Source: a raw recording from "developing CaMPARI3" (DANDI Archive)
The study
CaMPARI is a fluorescent calcium sensor that violet light converts permanently from green to red while calcium is high. Its fluorescence also dims reversibly on binding calcium, the opposite sign to GCaMP. To develop CaMPARI3, the authors expressed CaMPARI1 and candidate variants in mice with viral vectors and compared them by two-photon imaging of living visual cortex.

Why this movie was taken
To record CaMPARI1 variant 12 (PHP.N-capsid virus, retro-orbital injection) during visual stimulation in mouse phpV12-4, about 120 µm deep, excited at 950 nm. Stimulus type and timing are not stored. Left: fluorescence, fixed contrast. Right: same area, fall below each pixel's 85th percentile in this clip, in noise units (1 black, 17 white); dimming appears white. Clip 0-59.6 s, 150 frames of 0.4 s, each averaging 12 raw frames, smoothed in time and space (more on the right). It is a 172x172 px crop of a 512x512 field, placed using the authors' traces, not a random sample. No scale. Motion and bleaching are uncorrected; faint flickering mottle is noise, and movement, bleaching, stray light or vessel shadows can also show on the right.

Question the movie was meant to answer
Does the sensor's fluorescence change during the recording and, if so, where, when and for how long?

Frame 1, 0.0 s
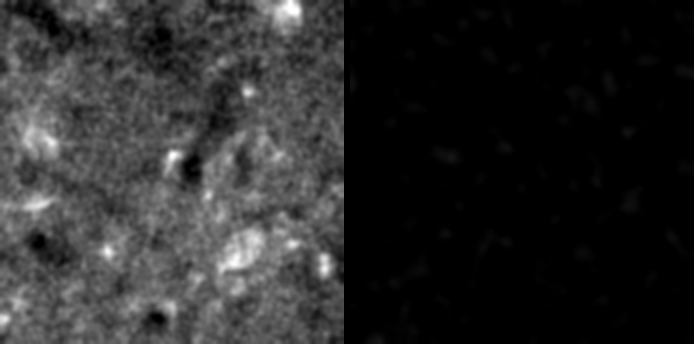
The tissue is the upper layers of living mouse visual cortex. About 120 µm down, near the layer 1/2 border, neuron cell bodies sit in neuropil, a felt of dendrites, axons and synapses. The virus reached the brain through the blood, so many cells carry CaMPARI1 variant 12, but unevenly. One well-labelled cell body, probably a neuron, is large and oval and tapers at one end into what may be the base of a dendrite. Fainter cells and small bright spots, perhaps dendrites cut in cross-section, lie in diffusely glowing neuropil. The dark round and elongated gaps exclude sensor and are probably blood vessels or unlabelled cells.

When a neuron fires, voltage-gated channels admit calcium, which binds the sensor's calmodulin and dims its fluorescence; as pumps and exchangers clear the calcium, brightness should return. Visual stimulation may drive such dips in cells tuned to the stimulus, and the recording asks whether this variant reports them.

At the outset the dimming map is almost black, including over the bright cell body, so the sensor is near its upper brightness level for this clip. That fits low resting calcium, with no sign of a response yet, though brightness alone does not give absolute calcium.

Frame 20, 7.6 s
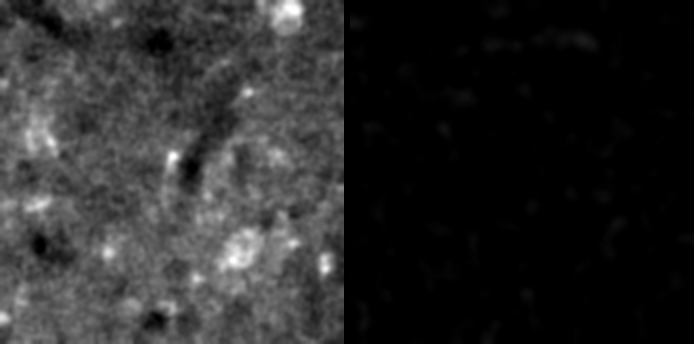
The large, well-labelled cell body probably undergoes one small calcium rise, while no other labelled structure dims as much. Its dimming appears at about 4.0 s, is greatest at 4.8-5.2 s and is gone by 6.8 s. At the low point the cell loses about 7% of its fluorescence, and the patch has the cell's own outline, averaging about 4 noise units against 2 for the strongest cell-sized patch elsewhere. A short burst of spikes could do this, with calcium entering, dimming the sensor and then being cleared over the next second or two. The tissue does not slide sideways, but the cell at the upper edge also dims by 2-3% around then, so a small focal shift could add to the dip, and I would call it probable rather than certain. The faint streak in neuropil at 7.6 s is no stronger than the mottle.

The cell now shows a brighter rim around a dimmer centre, probably cytoplasm around a nucleus. CaMPARI is normally kept out of the nucleus by an export signal, which supports the neuron reading.

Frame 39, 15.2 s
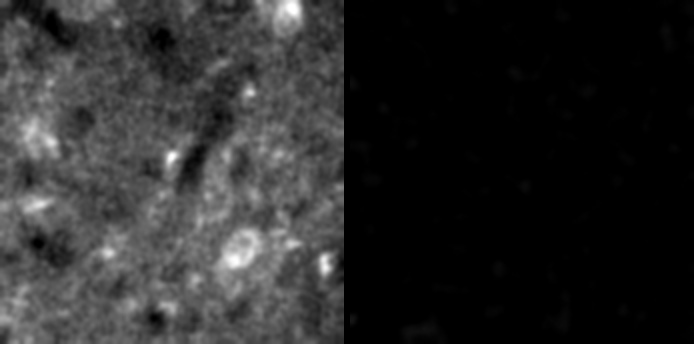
The tissue stays near its resting level, and the large labelled cell shows two weak calcium fluctuations that I cannot separate from other causes. Its fluorescence falls by about 3% from 8.0 to 10 s, lowest near 8.8 s, and by about 4-5% from 12.0 to 14.8 s, lowest near 12.8 s, returning to its upper level each time. With the stronger dip near 5 s, that makes three in one place, each lasting 2-3 s. Small bursts of spikes could cause this, and the dimming falls on the cell in each. However, these two are no deeper than the largest chance dips in similar-sized patches elsewhere, and near 12.4 s the cell at the upper edge dims by a similar fraction while the whole field loses close to 1%. A small focal or brightness change is therefore as good an explanation, and I would not count either as a response.

The other labelled cells and the neuropil show no sustained dimming of their own. By 15.2 s the map is almost black again, so no prolonged calcium rise is under way. Small or sparse firing could still go undetected.

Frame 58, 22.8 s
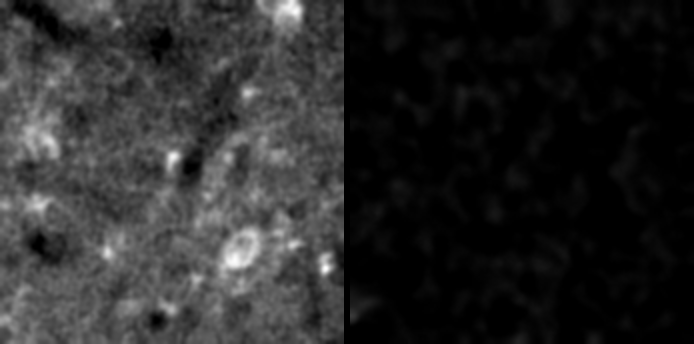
The tissue stays at rest: no labelled cell or dendrite shows a calcium rise that stands out from its surroundings. The large cell body, which gave three dips earlier, now holds its fluorescence within about 1-2%, so those dips did not continue as a regular series.

From about 19 s a weak mottle appears in the dimming map, eases near 21 s, and is more widespread by 22.8 s. It spreads through the neuropil without following the outline of any cell, because the whole field dims slightly: by about 1.5% near 19.2 s, with partial recovery, then by about 2% near 22.4 s. Bleaching alone would not recover in between. Many neurites taking up calcium together could do this, and neuropil activity in mouse visual cortex is known to be coherent over at least 200 µm (PMC5519560), but a small change of focus or overall brightness would look the same. The large cell's bright cytoplasmic rim and dimmer centre, probably its nucleus, vary in sharpness, as noise alone would make them do. If a visual stimulus came in this interval, it evoked no clear response in the labelled cells here.

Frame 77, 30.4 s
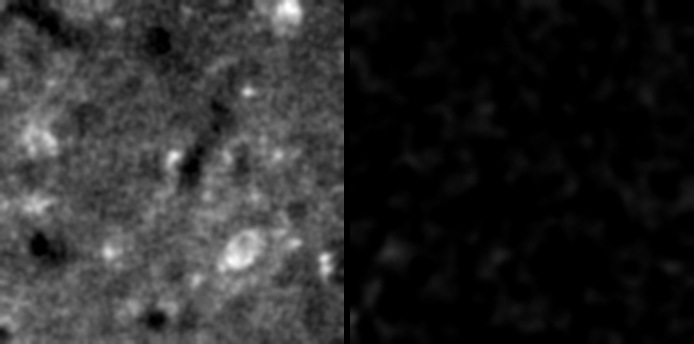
The neurons and neuropil remain near resting calcium, with no dip that would suggest a response. The large cell body stays bright throughout and has no patch of its own in the dimming map. Its dim centre, probably the nucleus, is less distinct at 26.4–29.2 s and clearer again by 30.4 s, consistent with noise or slight focal movement.

The neuropil mottle fades until the map is almost black at 26.4 s, then returns weakly by 30.4 s, because the whole field regains about 1.5% of its brightness and then loses most of it again. These swings are reversible and shared by the field, so they fit common neuropil activity or a small change in focus or overall brightness, and cannot be assigned to any cell.

One faint patch, of about 4-6 noise units, holds from about 23.6 s to 30.4 s over the dark gap left of the large cell. This gap holds little sensor and is probably a vessel, so the patch is poor evidence of neuronal calcium. A small change in vessel width or blood flow, or tissue movement, could deepen the shadow there for several seconds.

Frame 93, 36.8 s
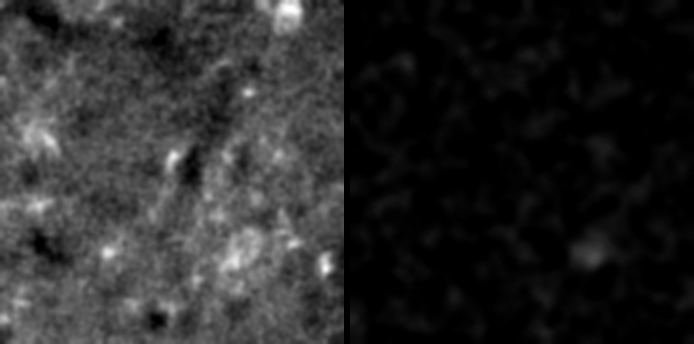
The large labelled cell body now gives the most convincing sign of a calcium rise so far. It stays bright, with a clear rim, through 35.6 s, then by 36.8 s its whole cytoplasm is visibly duller and a distinct patch matching the cell stands out in the dimming map. That is an onset within about 1.2 s, as expected if a burst of spikes opened voltage-gated calcium channels and calcium bound the sensor. Whether a stimulus drove it cannot be told.

The bright cell at the upper edge and most neuropil show no comparable dimming, which argues against bleaching or a fall in excitation light. A focal shift remains possible, because the bright spot beside the vessel looks more drawn out and the paired spots at the right edge have changed shape. Recovery over the next seconds would favour a transient, though movement can also reverse.

Before this, the tissue was quiet, and the faint patch over the probable vessel gap did not persist.

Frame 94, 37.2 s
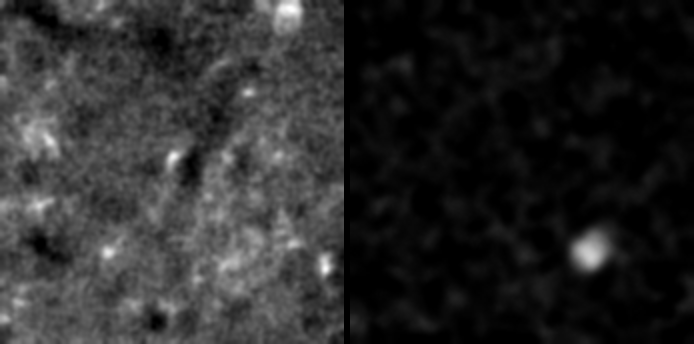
The large labelled neuron is undergoing a strong calcium rise. Within 0.4 s its dimming climbs from roughly 5 to 11 noise units averaged over the cell, well above the earlier dips, and its cell body fades almost into the surrounding neuropil. Such a steep fall fits a burst of spikes, each admitting calcium through voltage-gated channels faster than pumps and exchangers can remove it, so more sensor becomes calcium-bound. Temporal smoothing blurs the true onset, and spike number cannot be read from this.

The dimming fills the cell body and stops near its edge. The bright cell at the upper edge, the spot beside the probable vessel and the pair at the right edge keep their position and lose no more than about 2% of their brightness, against 15% for this cell. That makes the focal shift I left open at 36.8 s much less likely, and bleaching would not strike one cell so abruptly.

The field as a whole does dim slightly with it, by just over 1%. This could be shared neuropil calcium, but bright and dark structures dim alike, so a small overall brightness change or movement is as likely. Among labelled cells, only this neuron is clearly active. Whether a stimulus drove it remains unknown; recovery has yet to be seen.

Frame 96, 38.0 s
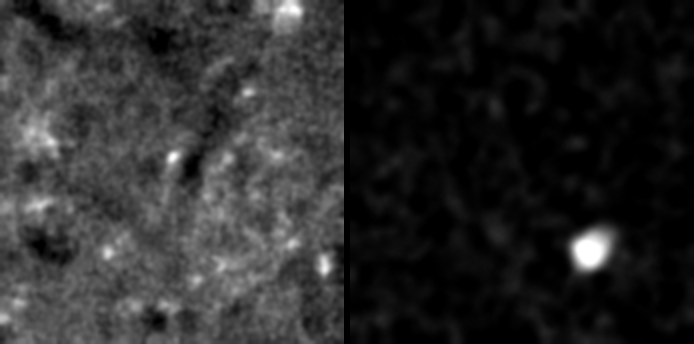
The neuron's calcium is still rising or holding high, with no sign yet of recovery. Its dimming passes the top of the map's range (17 noise units) by 37.6 s and stays there at 38.0 s, so the map's centre can no longer show whether calcium has peaked. The fluorescence itself, which is not clipped, has fallen by about 21% at 37.6 s and only about 1% more at 38.0 s, so the rise is levelling off. Calcium entry may be coming into balance with clearance, or most of the sensor may already be calcium-bound, leaving little brightness to lose.

The cell body is now hard to tell from the neuropil. Its bright tapered end, however, stays visible and loses only about 4–8% against 20–28% along the body. If that taper is a dendrite base, it shows little of the calcium rise; it may instead be a separate neurite lying against the cell. The map's own short taper lies at the opposite end of the cell and may be only its less strongly dimmed edge.

Nearby bright structures hold their positions and dim by no more than about 3%, and the field by 1.5%, which supports activity in this one neuron rather than movement.

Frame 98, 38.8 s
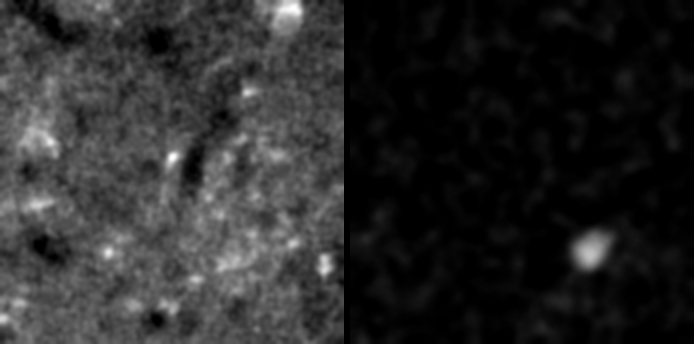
The neuron has passed its calcium peak and begun to recover. Its dimming still exceeds the map's range at 38.0 s, but the over-range core shrinks by 38.4 s, and by 38.8 s the whole cell body is down to roughly 12–13 noise units. The peak therefore fell around 37.6–38.0 s. Spiking has probably stopped or slowed, so pumps and exchangers now remove calcium faster than it enters, and sensor molecules that release it regain brightness. Calcium unbinding from the sensor, as well as clearance, could set this pace.

Recovery is only partial: the cell body remains hard to pick out from the neuropil. The dimming weakens in place, keeping the cell's tapered outline rather than spreading or sliding away, which supports a reversible calcium transient over movement or bleaching. The cell at the upper edge looks slightly crisper, so a small focal change is possible, but no other cell or neurite shows a matching signal.

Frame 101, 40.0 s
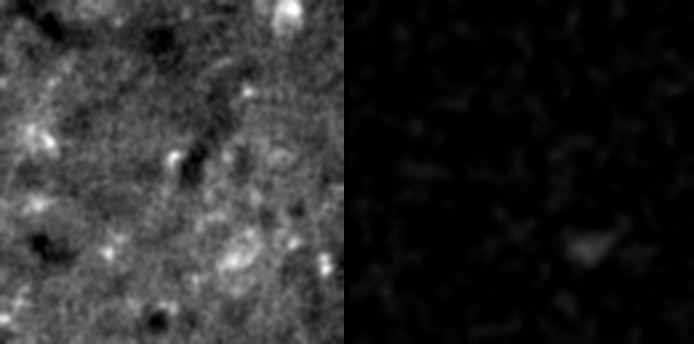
The neuron is clearing its calcium load but has not yet returned to rest. Its dimming falls steadily from about 13 noise units to 10, 7 and then roughly 5 by 40.0 s, while the bright cytoplasm re-emerges from the neuropil. Measured from its fluorescence, roughly a third of the peak fall remains. The signal halves in about 1.3 s without a rebound, so spiking has probably stopped, leaving pumps, exchangers and release from the sensor to set the pace. Unbinding matters here: purified CaMPARI1 releases calcium at 0.29 per second and CaMPARI2 at 1.43 per second (PMC6202339), half-times of about 2.4 and 0.5 s, so this recovery lies in a range the sensor itself could impose. Recovery makes a reversible calcium transient, about 3 s long so far, the best reading and rules out bleaching.

The remaining dimming is more triangular and reaches toward the blunt end, away from the cell's bright taper. Calcium might linger on that side, but the difference is only slightly above noise, so I would not read a dendrite from it.

A faint patch just beyond the cell stays near the mottle, and no other cell or neurite gives a convincing signal. The slight dimming of the whole field has recovered.

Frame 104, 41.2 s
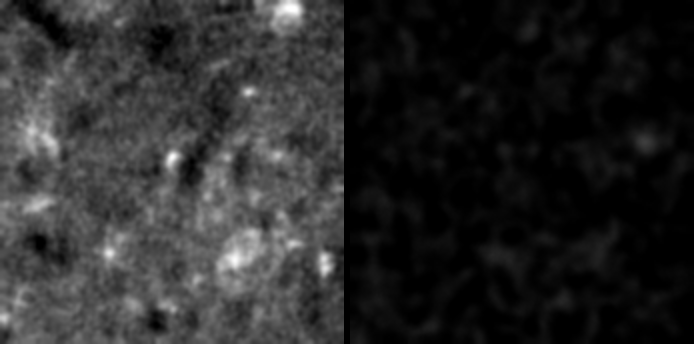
The neuron has cleared most of its calcium rise, but not all. Its dimming falls from about 5 noise units at 40.0 s to roughly 4 by 41.2 s, where the map can hardly tell it from the mottle, while the bright cytoplasmic rim and dimmer centre return. The cell's fluorescence is nevertheless still about 5% below its level before the transient, or roughly a fifth of the peak fall. The strong part of the transient therefore lasted about 4–4.5 s, with a rise of about a second and a slower decay that roughly halved every 1.3 s, leaving a weak tail. That is the shape expected when spikes admit calcium quickly and pumps, exchangers and sensor unbinding then set the pace. Recovery of brightness shows reversible dimming, not the permanent loss of green that photoconversion would leave.

The last faint remnant lies toward the blunt end, opposite the bright taper, and is too weak to show where calcium clears last.

A new small patch, about 7 noise units at its brightest point, appears above this neuron by 41.2 s, beside a faint ring-like structure that has shrunk to a spot. It is the strongest local dimming away from the large neuron so far. This could be another cell or neurite starting to respond, but its altered shape makes movement equally plausible.

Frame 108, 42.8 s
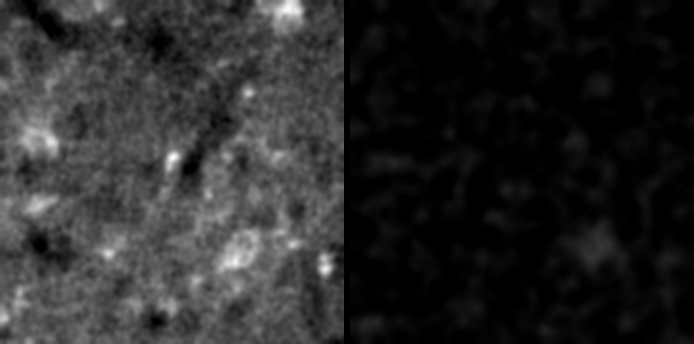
The large neuron is probably starting a second, much smaller calcium rise before it has fully recovered from the first. Its body is still about 3–4% below its earlier level at 41.6–42.0 s, then dims again from 42.4 s and reaches roughly 5 noise units by 42.8 s, 6–7% below rest, while its cytoplasmic rim looks slightly duller. A few renewed spikes would do this, admitting a little calcium while the pumps are still clearing the previous load. The dip is similar in size to the one near 5 s and far below the transient that passed 17 units. Neither the cell at the upper edge nor the field as a whole dims with it, which favours calcium over a change of focus or brightness. Growth and then recovery over the next second or so would favour it further.

The small patch above this neuron that I raised at 41.2 s fades into the mottle by about 42.4 s without growing, so it gives no good evidence that a second cell responded. The rest of the neuropil stays quiet.

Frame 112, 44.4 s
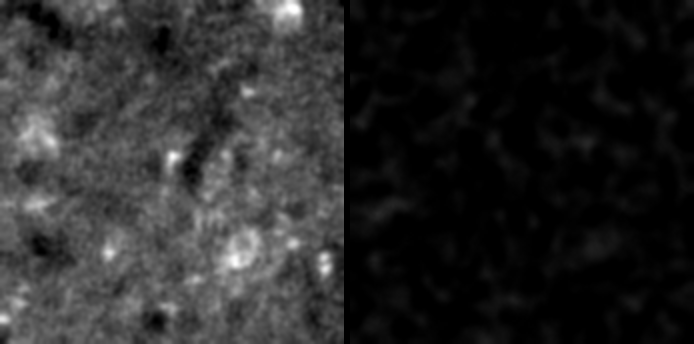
The large neuron is recovering from its small second calcium rise, but has not quite settled. Its dimming is greatest at about 43.2 s, averaging 5 noise units over the cell, where its fluorescence is about 7% below rest; it then weakens through 43.6 s and is barely above the mottle by 44.0–44.4 s. The cytoplasmic rim and dimmer centre are clear again over the same second. A few extra spikes, cleared by pumps and exchangers and then released by the sensor, would give this dip of about 2 s. Because the patch matches the cell while the field and the upper-edge cell stay steady, calcium is the better reading, although the signal is small and the large transient around 37–41 s remains much the clearest event.

At 44.4 s the cell is still 3–4% below its level before that transient, so release of calcium from the sensor, or clearance, is not finished. By 44.4 s a faint streak lies over the small bright structure near the left edge, which looks duller; at this strength movement or noise is as likely as calcium. The remaining neuropil stays quiet.

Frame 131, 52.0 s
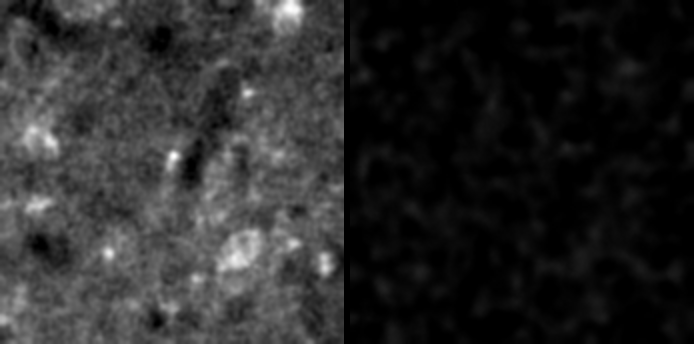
The large neuron first returns fully to rest, then gives another small dip that is probably a weak calcium rise. Its cytoplasm is bright and its dimming map almost blank from 45.6 to 48.0 s, and its fluorescence is back at its level before the large transient, so the pumps have left no detectable residue and the sensor shows no lasting loss of brightness.

From 48.4 s the cell dims again, and at 49.6 s a patch averaging about 5 noise units fills its outline while its fluorescence is about 7% below rest. It weakens by 50.8 s, but the cell stays 3–4% below its earlier level through 52.0 s. One or a few spikes could cause this, and the match to the cell's shape favours the cell itself. The dip is about as deep as those near 5 and 43 s. However, mottle rises across the field at that moment, the field dims by about 0.5%, and a second patch lies over the dark gap near the left edge, which holds little sensor, so slight movement may contribute. I would count it as probable only.

The streak near the left edge at 44.4 s is gone by 45.6 s, and no other cell or neurite responds convincingly. Whether any of this followed a visual stimulus cannot be told.

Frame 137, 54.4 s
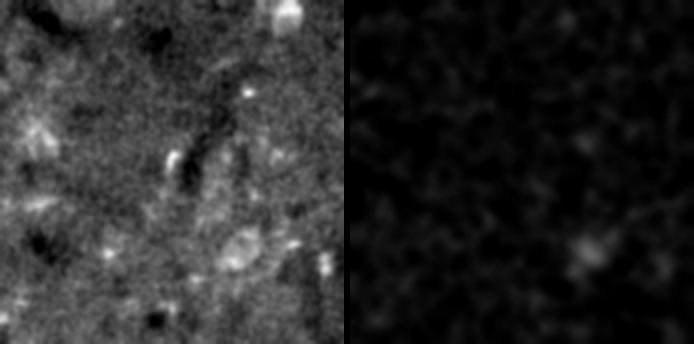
The large neuron is probably starting another calcium rise, the clearest since the transient around 37–41 s. After a weak dip near 52.4 s, shared with the whole field, its dimming stays near the mottle until 53.6 s, then reaches about 5 noise units at 54.0 s and roughly 7 by 54.4 s, while its cytoplasm becomes visibly duller. Renewed spiking would do this, with calcium entering faster than pumps and exchangers remove it. The signal already exceeds the small dips of 4–5 units but is well below the earlier peak. The strongest dimming sits on the cell body, with a weak extension to one side that is too faint to assign to a dendrite.

Some slight movement or brightness change is likely too: the small pair of spots at the right edge loses about 4% between 53.6 and 54.4 s, and a weaker patch appears above the neuron, beside the vessel. The cell at the upper edge keeps its brightness, however, and the large neuron dims by 5% as one shape, which favours calcium in this neuron. Further growth followed by recovery would settle the reading.

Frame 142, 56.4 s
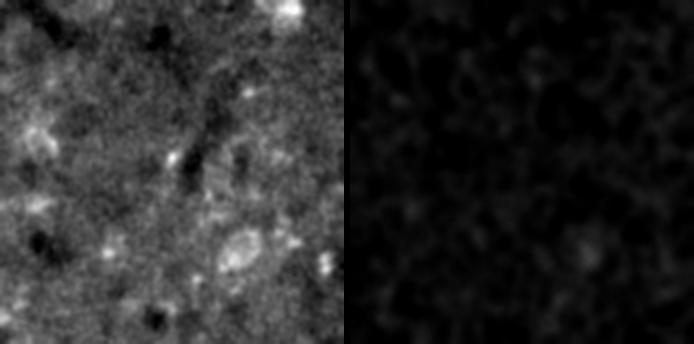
The large neuron has had a further calcium rise, smaller than the one at 37–38 s, and is now clearing it. Its dimming grows from about 7 noise units to 9 on average at 54.8 s, with over 12 at its strongest point, is only slightly lower at 55.2 s, then falls through about 7 and 6 to near 5 by 56.4 s as its cytoplasm brightens again. At the low point the cell has lost about 8% of its level just before the rise, against about 22% at 38 s. This growth and recovery supports the calcium reading I left open. A shorter or sparser burst of spikes probably let in less calcium, and pumps, exchangers and sensor unbinding now restore brightness, halving the loss in a little over a second, though the exact pace depends on where the resting level is drawn.

Some movement or brightness change overlaps: the small pair at the right edge loses about 6% by 54.8 s and only partly recovers. The strongest part of the dimming sits toward the tapered side of the cell's middle while its rim is already bright, so focus may shape it. The weaker patch above the neuron fades without growing, and no other cell responds convincingly. A stimulus link remains unknown.

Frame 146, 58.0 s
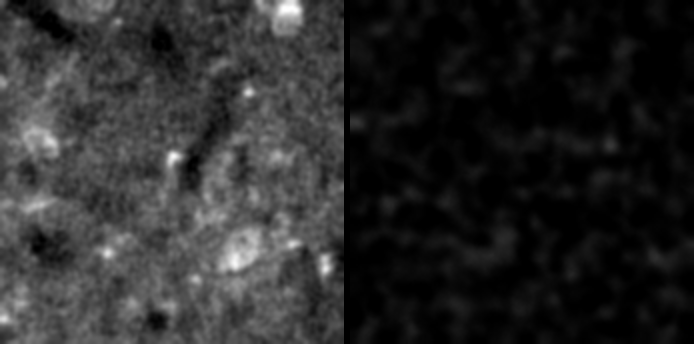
The large neuron has cleared this latest calcium load and is back at its level just before it. Its remaining dimming, about 5 noise units at 56.4 s, weakens at 56.8 s and merges with the mottle by 57.2 s, while the cytoplasm stays bright around a dimmer centre. The transient therefore lasted roughly 3–3.5 s, against 4–4.5 s for the strong part of the larger one, as expected if fewer spikes left less calcium for pumps and exchangers to remove. The sensor again regained its brightness, so it reported both rises in this cell reversibly. The cell is still 3–4% below its brightest level at 46–48 s, part of which is shared with a slow loss across the field.

A faint patch builds from 57.2 to 58.0 s in the neuropil between this neuron and the small bright spot to its left. It outlines no cell and stays near the mottle, which now forms weak bands elsewhere too. Noise or slight movement is likelier than local dendritic or axonal calcium.

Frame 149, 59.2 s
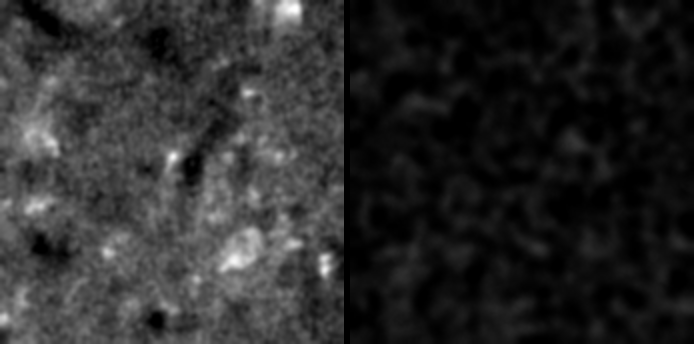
The tissue ends the clip near rest, with no new calcium rise in any labelled cell or neurite. The large neuron stays bright through 59.2 s and has no patch of its own in the dimming map. The faint neuropil patch beside it at 58.0 s breaks up by 58.4–58.8 s without growing, so it was not local dendritic or axonal activity that I can detect. Weak mottle then spreads across the field without following cells, because the whole field loses about 1% more and is now about 4% dimmer than at the start. Slow bleaching probably explains most of that drift.

Over the minute, then, the sensor reported two clear, reversible rises in one neuron, peaking near 38 s and 55 s, and probably smaller ones near 5, 43 and 49.6 s. This neuron was therefore active repeatedly, but with a quiet stretch of about 20 s before the large rise. Neighbours that stayed bright may have been silent, or fired too little to detect. A handful of unevenly spaced events without stimulus times cannot show whether a visual stimulus drove them.

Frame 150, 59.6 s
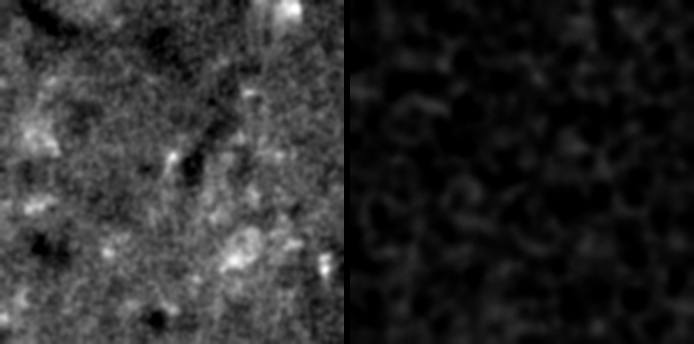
The tissue stays near rest in this last frame. The large neuron keeps its bright cytoplasm and has no distinct patch in the dimming map, so its calcium remains near the level it regained after the rise at 55 s.

Two faint curls of dimming become slightly clearer in the neuropil, one beside the labelled cell near the left edge, around a dim gap, and one above the small bright spot to the left of the large neuron. A ring could in principle be the cytoplasm of a weakly labelled cell taking up calcium around a sensor-free nucleus. However, neither stands above the mottle, which now reaches 5–6 noise units in many places as the field has slowly dimmed, and no matching labelled ring is visible in the fluorescence. Noise or slight movement is therefore likelier, and the clip ends before growth or recovery could test this. The rises in the large neuron remain the only convincing calcium events.

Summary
Neurons in the upper layers of mouse visual cortex carry CaMPARI1 variant 12. Spikes open voltage-gated channels, the calcium that enters binds the sensor and dims it, and pumps and exchangers then clear the calcium so brightness returns. One large, well-labelled cell body, probably a neuron, was the only clearly active cell. It gave a probable small rise near 5 s (about 7% dimming), two weaker dips at 8.8 and 12.8 s that could be focus, and then about 20 s of quiet. It dimmed distinctly at 36.8 s, lost about 22% of its fluorescence by 38.0 s, and recovered with a half-time of about 1.3 s. It was still about 5% dim at 41.2 s, dimmed again to about 7% at 43.2 s, and reached rest by about 45.6–46 s. A further probable rise came at 49.6 s (about 7%), and a clearer one began near 54.0 s, peaked at 54.8 s (about 8% below its level just before) and ended by about 57.2 s. Brightness returned each time, fully by 46–48 s and to within 3–4% at the end. No other cell or neurite responded convincingly.

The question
Yes: the sensor's fluorescence changes in one neuron, clearly twice and probably three times more. It dimmed strongly for about 4–4.5 s from 36.8 s, with a weaker tail to about 46 s that includes a small second rise, and for about 3 s from 54.0 s. The smaller rises near 5, 43 and 49.6 s lasted about 2–3 s each. Dimming that matched this cell's outline, little sideways movement, and recovery argue against bleaching and make movement an unlikely main cause, although small dips in the upper-edge cell near 5 s and in the paired spots at 54.8 s show that minor focus or brightness changes overlap. The movie answers where, when and for how long clearly for large events, but only partly for small ones: smoothing blurs onsets, the map clips the first peak, and stimulus timing is missing. One selected crop cannot show how common responses are.

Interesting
1. The large rise halved in about 1.3 s and the one at 55 s in roughly the same time, though the latter depends on where rest is drawn. Purified CaMPARI1 and CaMPARI2 release calcium with half-times of about 2.4 and 0.5 s (PMC6202339), so sensor unbinding could set the pace. Moderately sure of the pace, unsure of the cause. Recording spikes during imaging, and measuring this variant's unbinding rate, would separate these.

2. The whole field dimmed by about 0.5–1.5% during most of the neuron's dips, more often than chance alignment would give. Neuropil activity in mouse visual cortex is coherent over at least 200 µm (PMC5519560), so the neuron may have fired with shared input. Low confidence, because bright and dark structures dimmed alike, as a small brightness or focus change would also cause. A calcium-insensitive second fluorophore and stimulus or running records would decide.

3. At the peak the cell's bright taper lost only about 4–8% while the body lost 20–28%, so the taper may be a separate neurite rather than the neuron's dendrite, or a dendrite with little calcium. Low confidence at this resolution. A structural stack, and faster, less smoothed imaging of soma and dendrite together, would test this.

